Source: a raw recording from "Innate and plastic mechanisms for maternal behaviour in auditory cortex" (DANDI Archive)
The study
The authors image calcium in excitatory or inhibitory neurons of the auditory cortex of female mice while playing pure tones, recorded pup distress calls, or calls morphed in tempo. They ask how much of the cortex's sensitivity to pup calls is innate and how experience with pups and oxytocin shape it.

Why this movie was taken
It samples inhibitory neurons in the left auditory cortex, in vivo, of a C57BL/6 virgin female co-housed with a mother and litter. Prototypical calls (with the most common interval between syllables) and non-prototypical calls were played; the session name suggests j6a and j6b (prototypical) and j1a (non-prototypical). Sound times are not stored, so no brightening can be tied to a call. One grey panel, two-photon; a cell brightens as calcium rises with firing. The indicator, depth and scale are not recorded. Imaging rate 3.9 frames/s (0.256 s per frame); the clip runs 0 to 58.11 s, from raw frames 438-671 of 1220. A 7-frame running mean (1.8 s) blurs fast changes; smoothing 1.3 px; fixed contrast. Flickering grain is photon noise. Motion and bleaching are uncorrected. The excerpt was not chosen for its content and may be uneventful.

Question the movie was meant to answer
Do inhibitory neurons in an experienced female change their calcium signal during pup-call playback, and which ones, when and by how much?

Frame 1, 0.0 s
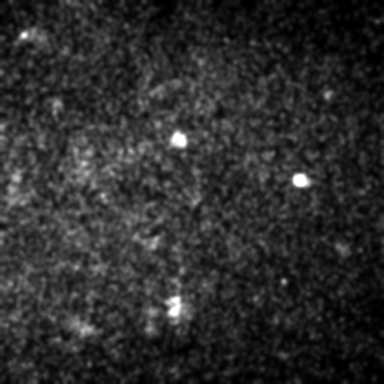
The auditory cortex here is represented by its inhibitory neurons, the GABA-releasing minority that sets when and how strongly neighbouring excitatory cells fire. When such a neuron spikes, voltage-gated channels admit calcium, the indicator brightens, and the signal fades over a second or more as pumps and buffers clear the ion. From other work, co-housing and oxytocin change the balance of excitation and inhibition in left auditory cortex, and excitatory cells then respond reliably to pup calls [PMC4649022]. This virgin has lived with a mother and litter, so the experiment asks whether her interneurons distinguish calls with typical syllable timing from calls with atypical timing.

A few cells stand out: two compact bodies, one irregular cell near the bottom of the field with a faint process-like trail, and a smaller bright-ended cell at upper left. A single frame cannot separate high calcium from heavy indicator expression. The cores of the compact bodies reach the top of the displayed range, so a darker nucleus could be hidden and their filled look says little about identity. Fainter bodies are probably resting, weakly labelled or out-of-focus somata, and the haze between them is probably neuropil, the mesh of dendrites and axons. Only later change will show which of these are firing.

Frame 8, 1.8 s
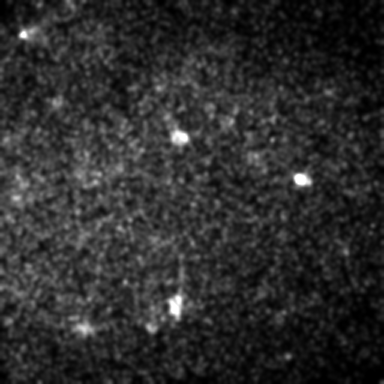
The inhibitory neuropil and several somata keep a high calcium signal across this interval, interrupted by one short dip that probably comes from a small movement of the cortex. Around 0.5-1 s the field shifts very slightly sideways and the neuropil, the central compact body and the irregular neuron lose roughly a tenth of their signal together; all three recover by about 1.5 s. Calcium clearance and refilling in every cell at once would not normally follow such a step in position, so movement is the better explanation. Isolated bright points that come and go here are probably photon noise rather than processes crossing the focal plane.

The irregular neuron extends a thin, nearly straight process from its soma, probably a dendrite, which identifies it as a neuron. That process strengthens up to about 1.3 s while the soma stays bright, as it would if firing had raised calcium in both. The upper-left cell gains about a third by 1.8 s, a weak candidate rise. The central and right-hand bodies end as bright as they began, though their cores are at the limit of the display, so a change at the top would be hidden.

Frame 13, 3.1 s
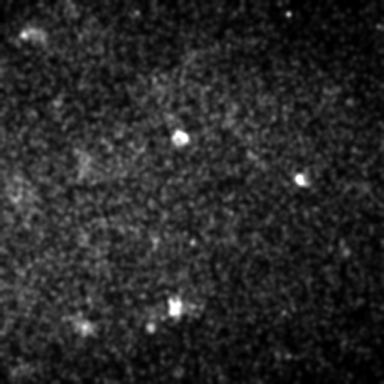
Calcium in the inhibitory neuropil begins to fall, and the irregular neuron's dendrite falls with it. The haze loses about an eighth of its brightness between 2.3 and 3.1 s, right across the field, and the straight dendrite drops to about a quarter of its earlier signal, while the soma it joins still looks fully bright. Small-volume dendrites and axons can clear calcium faster than a soma, which would give this order; a small change of focus could also hide a thin dendrite, but it would not easily dim neuropil everywhere while leaving the irregular and central somata bright.

The right-hand body loses at least a quarter of its signal over the same second, so it shares the decline and is not a constant fluorescent object. Its core had been at the limit of the display, so the true loss is probably larger. The central body stays bright and becomes rounder, with a slightly dimmer interior. If that persists, it would suggest a soma with indicator kept out of the nucleus. Since no sound times are stored, this shared fall cannot be tied to a call.

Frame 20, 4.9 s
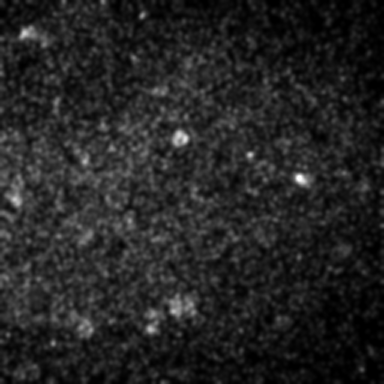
The irregular neuron's calcium now decays, following the fall in neuropil and dendrite. Its soma loses more than half its signal between 3.1 and 4.9 s without moving, on course for a decay with a time constant near two seconds, which fits clearance after a period of firing. The central body loses nearly a third and the right-hand body also keeps falling, so three somata decline after the shared high state at the start. This is the clearest coordinated change so far; a shift of focus is a weaker explanation, because the field's fine background texture stays the same.

A fainter body on the irregular neuron's far side changes in the opposite direction, strengthening as the bright soma fades. It is therefore more likely a separate neighbouring cell than a piece of the same soma spreading out.

The central body's interior still looks a little darker than its rim, now that its core is no longer at the limit of the display. This supports a neuronal soma with indicator mostly kept out of the nucleus, and makes an overfilled cell or debris less likely. The contrast is shallow and close to the photon noise.

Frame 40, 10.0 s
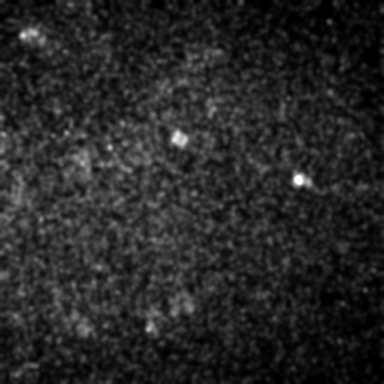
The irregular neuron finishes its decline and the neuropil stays quiet, while the right-hand body recovers on its own schedule. The irregular soma holds at a low level until about 7.2 s, then fades further to its dimmest at 9.7 s, less than a fifth of its signal at the start. Calcium returning to a low resting level would look like this. The fainter body beside it peaks near 6 s and dims by about 8 s, out of step with it, which again suggests a separate cell.

The right-hand body rises by about half from 5.1 s to 6.9 s and stays high to the end of the interval. The neuropil does not rise with it, so this is a candidate calcium increase in one cell. The central body shows a smaller, shorter increase near 7 s, and the upper-left cell peaks briefly near 9 s; both are only modestly above photon noise. The cell at the left edge fades by about 8 s, either from falling calcium or from leaving focus. The central body's dark interior is no clearer than before.

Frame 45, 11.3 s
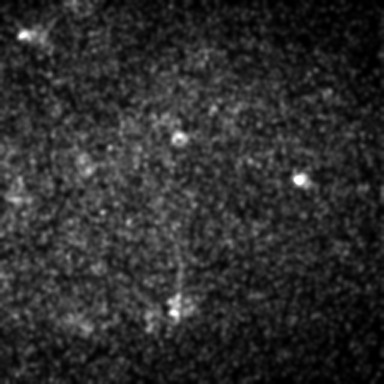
Calcium rises across the inhibitory neuropil, and the irregular neuron joins with both its soma and its dendrite. The haze brightens by about 15% between 9.7 and 11.3 s in every part of the field, most strongly in the middle and on the left. Neuropil sums the calcium of many labelled dendrites and axons, as shown for another interneuron population [PMC6338468], so this is probably a burst of shared activity in the local inhibitory network. The irregular soma climbs to about four times its low point of 9.7 s, and its straight dendrite, visible at 1.8 s, returns by about 10.5 s.

Firing explains these together: spikes raise calcium in the soma and can spread it along the dendrite, and the 1.8 s averaging turns a fast onset into a ramp. A brief focus shift cannot be excluded, but it would have to leave the background texture unchanged. Response is not universal: the central body is slightly dimmer, the right-hand body is steady, and the cell beside the irregular neuron does not rise with it. The upper-left cell gains modestly. Without sound times, this may be a response to a call or spontaneous.

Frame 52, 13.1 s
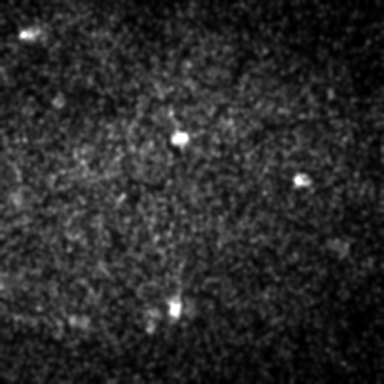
The irregular neuron reaches its calcium peak while the neuropil is already falling, and the central interneuron now rises too. The irregular soma is brightest at 13.1 s, more than five times its low of 9.7 s, whereas the haze peaks near 11.5 s and has lost about half its increase. Somatic calcium outlasting neuropil calcium is expected if the larger soma clears more slowly or keeps firing after the network burst; the fading dendrite fits the same order.

The central interneuron gains more than half its signal from 12.3 to 13.1 s. It follows the neuropil rise by more than a second, so it was either recruited later or driven separately. Its core becomes bright and filled, but bright pixels near the display limit and photon noise can hide a shallow nuclear shadow, so this is no proof of a new section. Two faint bodies, one at upper left and one at far right, also brighten between about 12 and 13 s. The right-hand body goes the other way and begins to dim. The network is therefore not acting as one unit.

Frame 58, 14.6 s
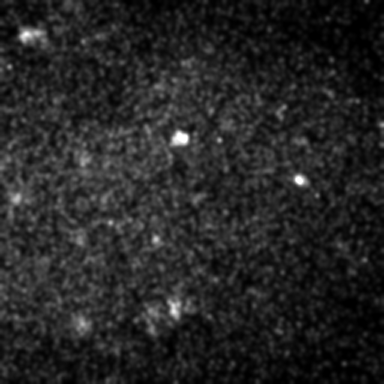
The irregular neuron now shows the decay expected after firing. Its soma loses about a third of its signal between 13.1 and 14.6 s without changing place, on course for a time constant near three seconds, and its dendrite weakens as well. Rise from 9.7 s, peak at 13.1 s and decay in place together make a convincing calcium transient. Its outline looks notched as it dims, but photon noise alone gives dim somata such irregular edges.

The neuropil has returned nearly to its baseline, and the faint upper-left body that brightened near 12.5 s fades again, so the network episode is ending. The central interneuron stays bright and filled, falling only slightly; continued firing or slower clearance could sustain it. The right-hand body continues its own decline, down by nearly a third since about 12 s. Its dimmer flank makes it look tighter as the total falls. Different cells thus leave the episode at different rates.

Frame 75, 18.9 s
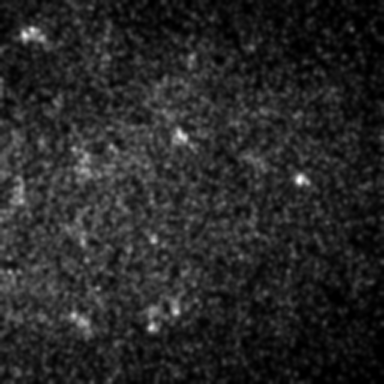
The inhibitory network quiets down, with the bright somata declining along separate courses. The irregular neuron's decay runs to a low near 18.4 s, completing the transient that peaked at 13.1 s. The central interneuron falls between 15.4 and 16.9 s, recovers partly at 17.4-17.9 s, then drops to little more than half its level of 14.6 s. The right-hand body falls to its lowest so far at 17.9 s and regains about 40% by 18.9 s. Renewed firing could produce these partial recoveries; since they happen at different times, a single field-wide loss of light would not.

A slight change of focus might still add to the central soma's dimming, since it ends with a more pointed profile. The left cell of the lower pair strengthens by 18.9 s while its right neighbour stays dim, so the two behave as separate cells. The cell at the left edge brightens modestly around 17.4-18.9 s, and the neuropil begins a small rise at the end. These last changes are only a little larger than photon noise.

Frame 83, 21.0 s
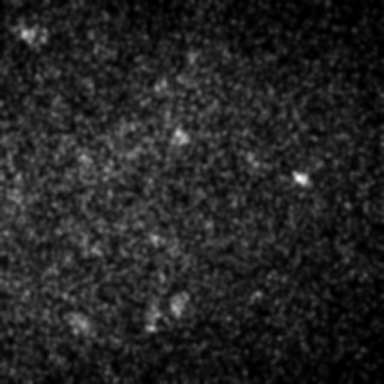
A second, weaker rise passes through the inhibitory neuropil and is over by the end of the interval. The haze peaks near 19.5 s, less than a tenth above baseline, and returns by 21.0 s. The irregular neuron, the right cell of the lower pair, makes a small bump peaking at 20.0 s, far below its earlier transient, while its left neighbour stays bright until about 20 s. The weaker somatic response accompanying weaker neuropil activity is what shared input would predict, although one pairing cannot establish it.

The right-hand body gains about a fifth to 20.5 s, a modest candidate rise. The central interneuron stays low and the upper-left cell dims. The left-edge cell and the dim cell to the left of the central interneuron fade back toward the neuropil; they are faint enough that falling calcium, photon noise and a small focus change cannot be told apart. The field also begins a slight vertical shift near 20.5 s, so the slow dimming of the central cell may be partly movement. No call response can be inferred.

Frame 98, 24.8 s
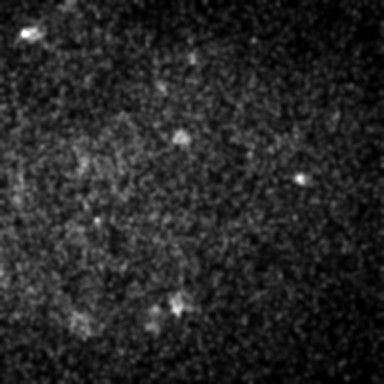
The upper-left cell makes a sustained candidate calcium rise, and the irregular neuron starts another one. The upper-left cell gains more than half its signal from 21.0 to 23.0 s and keeps climbing slowly to 24.8 s. Repeated firing could hold calcium high for that long. However, the cortex shifts slightly and vertically between 20.5 and 22 s, so part of this slow change may come from a small difference in focus.

The central interneuron falls to its dimmest at 22.0 s, about a third of its level at 14.6 s, then recovers to nearly twice that low. It moves opposite to the upper-left cell, and the same small shift could feed both; falling and returning calcium remains possible. The right-hand body peaks near 22 s and then loses about a third.

The right cell of the lower pair doubles its signal between 22.8 and 24.8 s while its left neighbour stays dim, so a shared focus shift is a poor explanation there. The dim cell to the left of the central interneuron and the left-edge cell change too little above noise to interpret.

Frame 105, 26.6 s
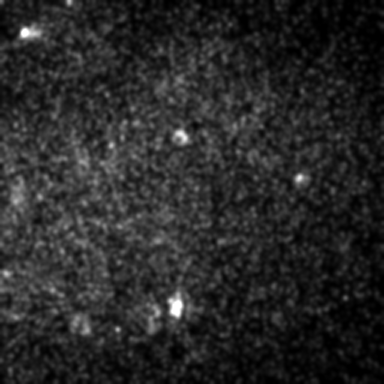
Another shared episode begins: calcium rises in the neuropil and the right cell of the lower pair produces a strong transient. The haze brightens by about 15% to a peak near 25.9 s, mainly on the left and in the middle of the field. The lower neuron keeps climbing to 26.6 s, to nearly four times its low of 22.8 s, while its left neighbour stays dim. Calcium entering one soma faster than it is cleared explains this, and the difference between touching neighbours argues against a change of focus and for two separate cells.

The pairing repeats the one at 10-13 s, when the same neuron rose with the neuropil. This time its long dendrite is not clearly visible, so dendritic calcium either rose less or is lost in noise. The left-edge cell also brightens to about 26.1 s along with the neuropil, a candidate second participant. The upper-left cell creeps up, the central interneuron changes little beyond noise, and the right-hand body dims. The inhibitory cells thus take part selectively. Whether a sound triggered the episode cannot be known.

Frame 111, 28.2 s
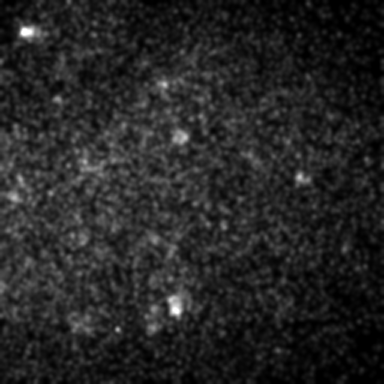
The right cell of the lower pair passes its peak and starts to decay as the neuropil returns to baseline. Its soma is brightest near 26.9 s and loses about a quarter by 28.2 s, still in the same place, with its left neighbour unchanged. The haze had already peaked about a second earlier and is back near baseline, so the soma again outlasts the neuropil, as it did around 13 s. Clearance after firing is therefore the simplest reading; the two stacked bright parts it ends with are within what photon noise produces in a soma of this size.

The left-edge cell fades with the neuropil, as expected if it shared the episode. The upper-left cell remains high throughout, so sustained firing is possible, though strong indicator signal without new firing would look the same. The central interneuron varies only within noise and the right-hand body stays low. Brief points near the lower pair and above the central cell are too short-lived to identify as processes.

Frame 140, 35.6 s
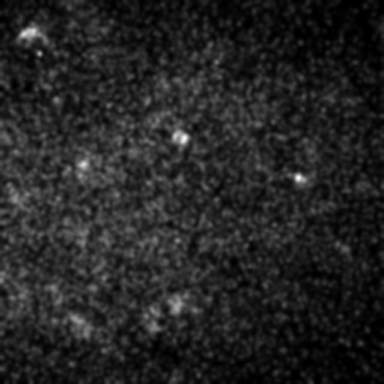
The right cell of the lower pair fires again before its calcium has cleared, giving the clearest single-cell rise and fall so far. Its soma drops to a minimum at 30.0 s, more than doubles to a peak at 31.7 s, and then decays in place to less than half by 35.6 s. A renewed bout of spiking followed by clearance explains the sequence, and its left neighbour does not follow. Unlike the rises at 10 and 25 s, this one has only a slight neuropil increase, near 31.5 s in the middle and right of the field, so the cell can be driven without a large network episode.

The upper-left cell dips and recovers almost in step, with a minimum at 30.2 s and a peak at 31.7 s. Common input could link the two cells; a brief focus shift at 30 s is the main alternative, but the right-hand body rises by about half over those same seconds instead of dipping. The small patch above the lower pair brightens near 32 s. The central interneuron gains about half between 31.2 and 34.3 s, later than the others, then eases slightly. These staggered times favour activity in individual cells.

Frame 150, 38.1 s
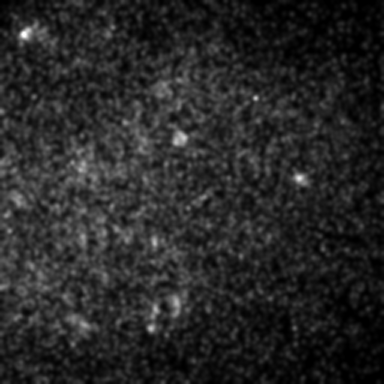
Calcium rises once more across the inhibitory neuropil, from about 37 s, while most somata stay low. By 38.1 s the haze is more than a tenth brighter, chiefly on the left. The lower pair's right cell, which joined the network rises near 11 and 26 s, has not joined by 38.1 s, so neuropil activity does not always bring this neuron along. Different cells or afferent drive may be responsible.

The upper-left cell falls to about two-thirds of its level at 35.6 s by 37.1 s, then regains most of it by 38.1 s as the neuropil rises. Clearance followed by renewed firing would explain this. The left-edge cell brightens near 36.9 s and fades by 38.1 s, a weak candidate. The central and right-hand cells are modestly dimmer.

A faint line between the lower pair and the lower-left cell at 37.4-37.6 s might be a neurite but is too brief to identify. The dark gap between the lower pair persists from earlier frames while only its right cell has shown large transients, which supports two separate cells rather than one soma around a nucleus.

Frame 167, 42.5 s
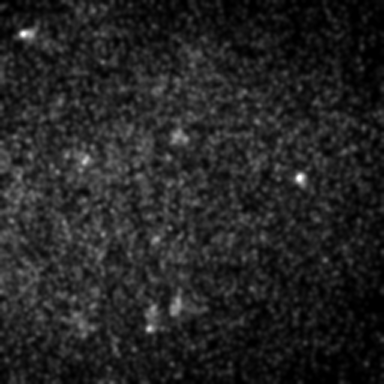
The neuropil episode peaks and fades, and the upper-left cell goes through a rise and the start of a decay. The haze is brightest near 38.7 s, about 15% above baseline, and returns by about 42 s. The upper-left cell gains about 40% from 38.1 s to a peak at 41.0 s, then loses more than a quarter by 42.5 s. Its peak follows the neuropil by about two seconds, consistent with longer firing or slower clearance in the soma.

The lower pair's right cell makes only a small bump near 39.7 s, much weaker than its transients around 13, 27 and 32 s. The network state, the cell's input or its own excitability must differ between episodes if this is all firing.

The right-hand body gains about a quarter after 41.0 s and holds it to 42.5 s, a modest candidate rise. The central interneuron stays low, with ups and downs about as large as photon noise. The dim cell to its left and the patch above the lower pair vary, but too weakly to interpret as movement or firing.

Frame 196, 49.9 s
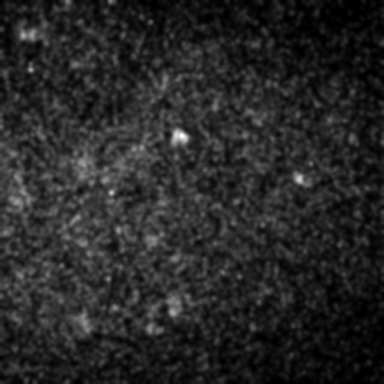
The central interneuron makes its most sustained candidate calcium rise so far while the neuropil remains quiet. Its soma nearly doubles from 42.5 s to about 47 s and stays high to 49.9 s. Repeated firing could hold calcium up for these seconds, and the neuron does this without a network episode. A slow change of focus cannot be ruled out for a rise this gradual. Its interior again looks slightly darker than its rim in places, in keeping with a nucleus that mostly excludes the indicator, but the contrast is too close to noise to tell one section from another.

Other cells take different courses. The upper-left cell falls by almost half from 44 to 45.6 s, recovers slightly, and reaches its lowest level near 49 s, so its earlier brightness was not simply constant labelling. The right-hand body peaks briefly near 45.6 s, then drops by more than a third to 49.4 s. The lower pair's right cell fades to a minimum near 47.4 s and starts to return. These opposite directions argue against a field-wide change in light or bleaching.

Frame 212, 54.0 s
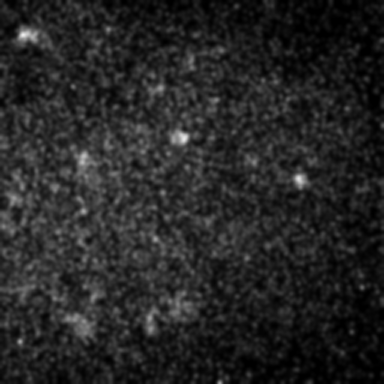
Another shared rise passes through the inhibitory network, with several cells joining it. The neuropil peaks near 50.7 s, about a tenth above baseline across much of the field, and is back by about 53 s. The right-hand body gains about half by 51.7 s, the lower-left cell strengthens to 51.7 s, and the lower pair's right cell peaks at 52.0 s before losing half its signal by 53.8 s. These somatic peaks follow the neuropil by about a second, as they did near 13 and 27 s, which fits a network burst with slower calcium clearance in cell bodies. Common movement is less likely, since the fine background texture is unchanged.

The central interneuron climbs slightly further to about 52 s, then dims by more than a quarter by 54.0 s, completing the rise that began after 42.5 s. Clearance after sustained firing could cause this. The upper-left cell rises gradually through the interval and is still high at the end, and the dim cell to the left of the central interneuron brightens near 53 s. The lower pair's response is much smaller than its earlier transients. No sound times are available to say what evoked the episode.

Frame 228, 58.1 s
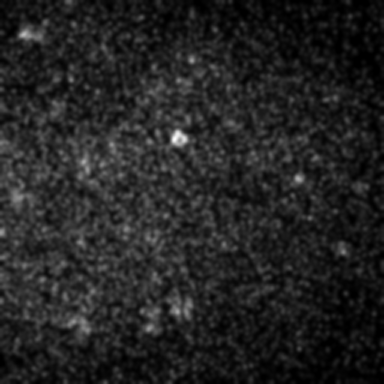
The network ends the clip in a quiet state, with small, staggered changes in individual cells. The lower pair's right cell makes a last modest rise, doubling from 53.8 s to a peak at 55.8 s and decaying by about 57.5 s, shortly after a slight neuropil increase near 55 s. The upper-left cell peaks at 54.8 s and loses about a third by 58.1 s, as clearance would predict. The central interneuron regains about a quarter by 55.5 s and stays bright, with an interior slightly darker than its rim, as for a nucleus that mostly excludes the indicator. The right-hand body falls to about half its level of 54 s, its dimmest in the clip. A faint, probable soma emerges at far right from 57.3 s, where one was visible at 0.0 s.

Over the whole clip, the lower pair's right cell gives the best evidence of firing: repeated rises and decays in place, the largest four- to fivefold. The neuropil also rose several times across the field. Small shifts of focus may contribute to slower changes in the central and upper-left cells. Without sound times, the frames cannot say whether any of this was a response to calls.

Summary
Inhibitory interneurons release GABA to control when and how strongly cortical neurons fire. Spikes admit calcium and the indicator brightens until the calcium is cleared. Here the network was active in episodes. Neuropil calcium was high at the start and fell by 4 s, then rose by about 10-15% near 11.5, 25.9, 38.7 and 50.6 s, with weaker rises near 19.5 and 55 s. The right cell of the lower pair (the irregular neuron) was bright at the start, decayed, and then rose to peaks at 13.1, 26.9 and 31.7 s, the first more than fivefold above its low, each followed by decay in place over two to four seconds. Its dendrite brightened with it at 0-2.5 and 10-12 s. It barely joined the episodes at 38.7 and 50.6 s. The central interneuron rose near 13 s, was dimmest at 22 s, and rose again at 42.5-52 s. The upper-left cell rose at 21-29, 37-41 and 49-55 s.

Firing is the best explanation for the lower neuron: it changed in place, its left neighbour did not follow, and the background texture stayed the same. Most apparent changes of outline are no larger than photon noise gives a still cell, and most brief bright points last just as long as the averaging window. The cortex did shift slightly after 20 s, so focus may contribute to slow changes in the central and upper-left cells.

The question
The movie answers part of it. Inhibitory neurons did change their calcium signal, selectively and by large amounts, but sound times are missing, so no change can be tied to a call or to typical versus atypical timing. The best case is the lower pair's right cell (9.7-18.4, 22.8-30.0 and 30.0-36 s), with the neuropil rises as evidence of shared activity. The central (42.5-54 s) and upper-left cells are weaker candidates. Early amplitudes are lower limits because bright cores reached the limit of the display. The episodes could be sound-evoked, spontaneous or linked to arousal or movement, none of which is recorded here.

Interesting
1. Large neuropil rises came near 11.5, 25.9, 38.7 and 50.6 s, and several somata peaked one to two seconds later. In striatal cholinergic interneurons, neuropil sums the population's activity and decays faster than the somata [PMC6338468]; the same may hold here. The rises are fairly certain, their cause is not. Aligning them to sound times, running and pupil size would test it.

2. The right-hand body fell from very bright at 0.0 s to weak at 58.1 s, with partial recoveries near 7-12, 22, 30.5 and 51.5 s. Bleaching alone does not explain the recoveries, and the central and upper-left cells did not follow. Falling activity, uneven bleaching or tilt could contribute. Motion-corrected traces with a calcium-independent second marker would separate these.

3. The central soma's interior is slightly darker than its rim when frames are averaged, so the indicator is probably partly excluded from the nucleus, as in a neuron that is not overfilled. Confidence is moderate, because single-frame rings are within noise. A depth stack would confirm it, and post-hoc staining could identify the interneuron subtypes.

